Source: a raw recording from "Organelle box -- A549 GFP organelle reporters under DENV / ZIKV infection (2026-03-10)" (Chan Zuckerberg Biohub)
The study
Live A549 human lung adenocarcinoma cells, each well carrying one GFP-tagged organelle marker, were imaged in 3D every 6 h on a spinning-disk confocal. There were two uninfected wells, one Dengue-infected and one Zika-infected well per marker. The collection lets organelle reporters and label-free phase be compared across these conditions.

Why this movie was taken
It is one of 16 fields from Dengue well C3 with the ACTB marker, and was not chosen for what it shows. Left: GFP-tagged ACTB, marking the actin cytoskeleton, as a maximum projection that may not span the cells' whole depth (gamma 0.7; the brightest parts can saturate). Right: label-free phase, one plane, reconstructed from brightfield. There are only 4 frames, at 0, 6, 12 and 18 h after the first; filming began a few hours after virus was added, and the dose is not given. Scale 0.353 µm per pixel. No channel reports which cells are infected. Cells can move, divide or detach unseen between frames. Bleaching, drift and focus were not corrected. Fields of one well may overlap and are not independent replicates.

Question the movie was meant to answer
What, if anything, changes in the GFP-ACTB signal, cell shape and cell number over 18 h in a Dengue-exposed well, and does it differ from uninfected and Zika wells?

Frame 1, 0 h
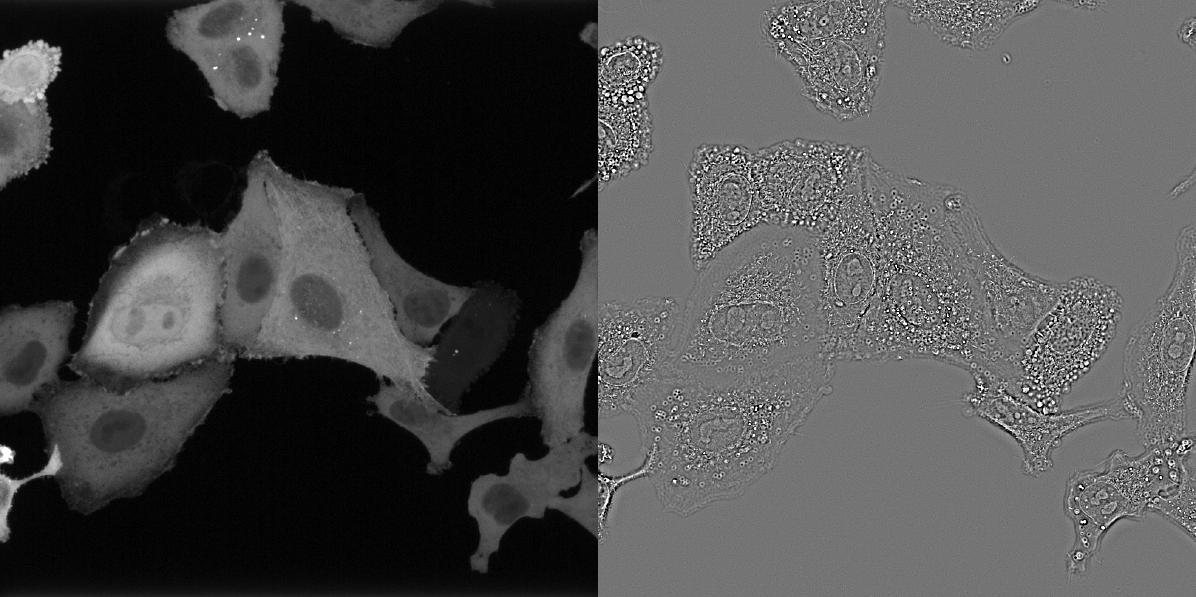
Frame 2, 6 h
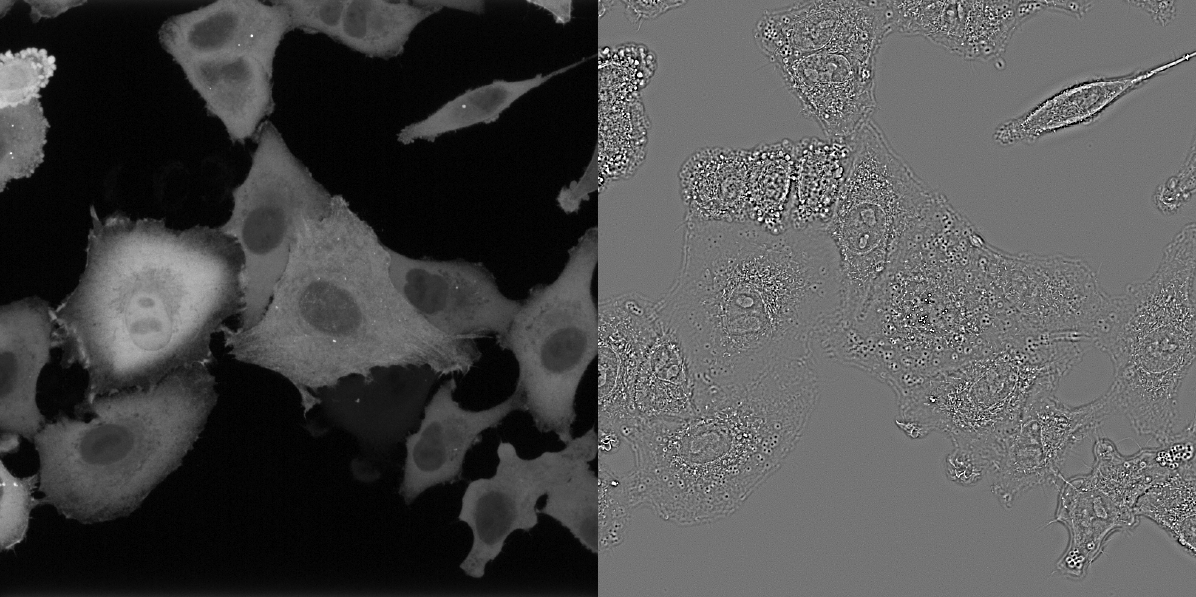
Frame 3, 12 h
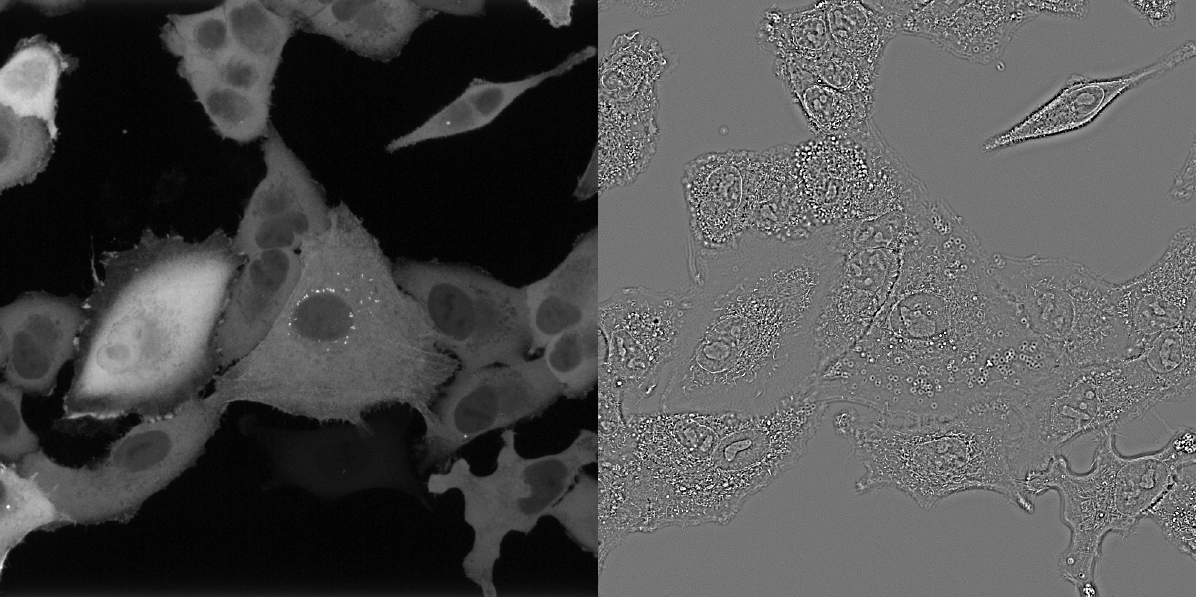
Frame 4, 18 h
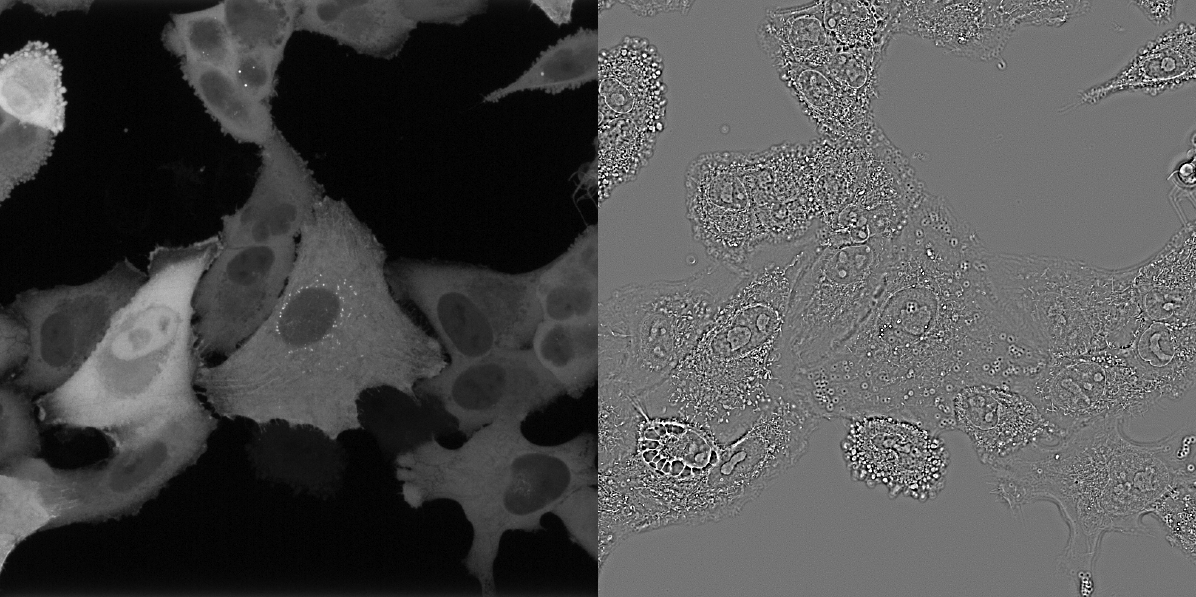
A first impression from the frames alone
One GFP-poor cell fills with large vacuoles around its nucleus within 6 h. Frames: the cell looks ordinary in phase at 12 h. At 18 h a ring of large round vacuoles surrounds a nucleus that still shows nucleoli, and the cell remains in place between intact neighbours. Knowledge: Zika causes paraptosis-like vacuolation with swollen ER in human muscle cells (PMC7508361, cited in the notes). Inference: Dengue-driven ER or endosome swelling is possible. Macropinocytosis, PIKfyve-type endolysosomal swelling or unrelated stress would look the same. Infection is unmarked, and the earlier comparison found only three such cells in this well.

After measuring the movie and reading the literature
Some dengue-well cells abruptly fill with vacuoles
In three of three microscope fields from one dengue-exposed well, a few human lung cells that had looked ordinary were packed with micrometre-sized bubbles around an intact nucleus at 18 h, while one Zika field and two uninfected fields had no clear case; whether dengue caused it was not tested.

What cannot be tested comes first. No channel shows infection, there is one dengue well, and no membrane marker labels the vacuoles; cause and compartment are therefore inference.

What is seen is solid. A GFP-negative cell in the lower left looks ordinary at 12 h. At 18 h its nucleus, nucleoli still visible, is encircled by phase-dark, bright-rimmed compartments 2-4 µm across. Neighbours are unchanged and phase brightness is stable. Dengue field 5 supplies what this cell cannot, GFP contrast: two adjoining GFP-positive cells convert in the same interval, and their vacuoles are dark holes in the cytoplasm inside a smooth outline, lower in GFP than their surround in 27 of 30. They are internal, not blebs. GFP is a maximum projection and phase one plane; projection would tend to hide such holes, not create them.

Clear cases occur at 18 h in 3 of 3 dengue fields, in 4-6 of very roughly 100 cells, and in 0 of 1 Zika and 0 of 2 uninfected fields. Scored on shuffled tiles, 4 of 12 dengue tiles and 0 of 12 others were positive, with one Zika tile ambiguous. Masking was partial because I had seen the fields. The fields share a well, so the nominal chance of about 0.05 says nothing about dengue as cause.

Measurements disagree in part. A phase detector gave 5, 16 and 12 clustered hits in the dengue fields at 18 h and none elsewhere, but some hits are blebs, looser settings gave a few at 12 h in field 11, and a strict setting missed everything. A GFP-only detector did not separate the conditions, with its most hits in the Zika field, but missed the obvious pair too. The claim therefore rests on visual scoring backed by one phase measure.

The best explanation is endomembrane swelling late in dengue infection (about 55%); a well or stock effect is the main rival (about 35%). ER swelling is slightly favoured by analogy with Zika; macropinosomes can vacuolate A549 too.

No paper accompanies the record. The nearest opened paper reports Zika vacuolation in muscle cells; dengue coculture vacuolates monocytes; one dengue-A549 study saw no obvious change at 28 h. Monel 2017 could not be opened. What is left as new is this look and timing in a dengue-exposed A549 well: a new case of a known kind. Decisive tests: blind scoring of all fields and reporters, replicate wells, ER and endosome markers, and dsRNA or NS3 staining.

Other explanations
1. Macropinosome or endolysosome swelling: about 45% as to compartment. For: A549 makes tracer-filled macropinosome vacuoles under jaspine B. Against: no specific evidence here.
2. Well, medium, virus-stock or spontaneous stress effect, not infection: about 35%. For: one well per virus, non-independent fields. Against: no clear case in 2 uninfected wells, but one field each, sparser than some dengue fields (GFP-positive area 49-58% at 18 h against 50-78%).
3. Bystander effect of a secreted factor: about 5-10%. For: dengue coculture vacuolates monocytes in association with TNF-alpha. Against: adjacent cells are normal.
4. Surface blebs: under 5%; GFP holes lie inside the outline in the field 5 pair. In the GFP-negative main cell this rests on resemblance.
5. Focus, projection or reconstruction artefact: under 2%. Phase is a single plane and GFP a maximum projection, yet both show the holes in field 5; projection tends to fill holes, not create them, and neighbours are unaffected.
6. Cell-in-cell or multinucleate structure: under 3%; many small compartments around one nucleus.

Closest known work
Nearest opened: PMC7508361 (passages), Zika-infected human myoblasts with paraptosis-like vacuolation and ER changes. Same: vacuolation in flavivirus-infected human cells. Differs: Zika, muscle, EM at 48 h. Left as new: the look and the 6 h timing in a dengue-exposed A549 well.
PMC5470047, Monel 2017 (not available; known through citing papers): Zika, massive ER-derived vacuoles. Whether it tested dengue or A549 was not checked.
PMC6971992 (passages): review of Zika ER-derived vacuoles and paraptosis-like death.
PMC9555206 (passages): Zika neural progenitors, 217 of 247 infected cells with vacuoles. Differs: virus, cell.
PMC8121593 (passages): dengue coculture, vacuolated monocytes 83% against 24% mock at 24 h. Differs: blood cells, no replication measured.
PMC3966871 (passages): dengue-2 in A549, no obvious morphology change at 28 h. Same line; opposite result; serotype here unknown.
PMC9267113 (passages): jaspine B macropinosome vacuoles in A549; no virus.
PMC11721386 (searched inside): flavivirus-ER review, no match for vacuolation.
PMC4823927 (not opened; abstract): dengue ER stress and autophagy protect cells.

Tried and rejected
Rejected: blebs, focus or contrast artefact, cell-in-cell. Not counted as vacuolated: blebbing clusters in DENV_5, a bleb-covered pair in uninfected1_5, coarse cells in ZIKV_2. One ZIKV_2 cell (x 370, y 380, 18 h) has large rounded profiles and stays ambiguous; it was also ambiguous in masked scoring. GFP-only detector did not discriminate and failed its positive control. The phase detector depends on its threshold. Main-cell GFP ratio unused, because that cell has no GFP. Not run: other fields, other reporters, viral staining, replicate wells.

